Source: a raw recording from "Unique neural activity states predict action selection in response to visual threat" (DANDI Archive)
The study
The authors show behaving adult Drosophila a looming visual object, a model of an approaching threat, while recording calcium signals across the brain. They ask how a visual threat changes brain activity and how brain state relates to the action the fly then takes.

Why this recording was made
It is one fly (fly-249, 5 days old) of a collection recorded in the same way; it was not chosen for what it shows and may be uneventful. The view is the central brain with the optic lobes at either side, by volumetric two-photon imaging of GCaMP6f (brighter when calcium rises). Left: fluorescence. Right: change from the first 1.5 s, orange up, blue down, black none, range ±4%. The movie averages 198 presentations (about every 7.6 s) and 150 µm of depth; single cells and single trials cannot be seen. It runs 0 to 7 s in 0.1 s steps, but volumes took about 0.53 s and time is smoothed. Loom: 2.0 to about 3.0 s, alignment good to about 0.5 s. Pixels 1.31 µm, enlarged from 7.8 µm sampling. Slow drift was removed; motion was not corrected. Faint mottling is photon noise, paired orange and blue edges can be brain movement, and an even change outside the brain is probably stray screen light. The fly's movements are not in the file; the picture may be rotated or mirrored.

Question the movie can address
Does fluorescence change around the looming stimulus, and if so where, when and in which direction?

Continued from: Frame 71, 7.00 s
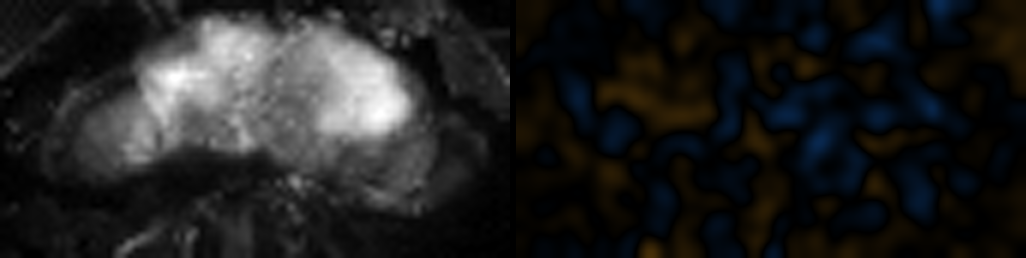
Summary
In other work on flies, visual projection neurons of the lobula carry looming signals to optic glomeruli in the lateral central brain (PMC5293491), where descending neurons can trigger escape. In this fly's average, neuropils along the likely route respond on one side only. Until about 2.4 s no region rises convincingly. A weak candidate at 2.5 s becomes a clear calcium rise by 2.7 s, in the medial optic lobe and adjoining lateral central brain. The medial focus reaches the 4% display limit at 2.8 s, but the fluorescence itself peaks near 8% at 3.1 s. The lateral central brain peaks near 4% at 3.1 s and falls from 3.3 s. The outer optic lobe looks weak in the change map (about 2%) because dim tissue is damped. Its fluorescence rises about 7%, peaking near 3.2-3.3 s. All three fade in place, and the outer lobe falls as steeply as the focus, slightly later. By 4.2 s only a faint residue remains, and it is lost in noise by 4.6 s. Calcium was probably cleared once visual drive weakened, although slow volumes and smoothing shape the time course. No convincing later response follows.

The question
The movie answers partly: clearly for the presence, side and direction of the main change, less so for its timing and cause. Fluorescence rises around the loom in the optic lobe and lateral central brain of one side (2.70 and 3.30 s, against 0.00 s), peaks at about 3.1 s and is nearly gone by 4.20 s. The 0.5 s alignment uncertainty prevents an exact latency. No decrease is convincing: the opposite rim's dip starts before the nominal loom, a tissue shift of about 0.1 µm would supply roughly half of it, and even dimming outside the brain fits stray light. Without behaviour, visual drive cannot be separated from movement-related activity. Four other flies of the collection respond in broadly the same regions, peaking at 3.0-3.2 s, but on both sides, so the site and timing recur and the one-sidedness does not.

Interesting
1. The response is strongly one-sided: the focus rises about 8%, while no opposite patch exceeds the roughly 1-2% seen at loom-free times. In four other flies the weaker side reached about 45-90% of the stronger one. Brain tilt hiding the matching neuropil, or an object off to one side for this fly, could explain it. I am confident of the asymmetry here, but not of its cause. Looms from left, right and centre, with registered volumes, would test it.

2. The medial optic-lobe focus and lateral central brain are separate peaks, joined by a weaker zone. They could be projection-neuron terminals or lobula layers and their central targets. The separation is fairly clear, but the identities are guesses. Depth-resolved imaging in LC4 or LPLC2 lines, with silencing of those cells, would test whether the central rise depends on them.

3. The outer optic lobe, perhaps medulla, trails the focus by 0.1-0.2 s on both the rise and the fall. Most medulla output runs to the lobula (PMC5293491), so a later outer signal is not the order expected of feedforward flow. Planes scanned later in each 0.53 s volume could produce the delay, as could neurons responding to the object's disappearance. Confidence in the rise is high, in a neural delay low. Other flies show a smaller lag or none. Faster single-plane imaging, with the object held at full size for varied times, would separate these.

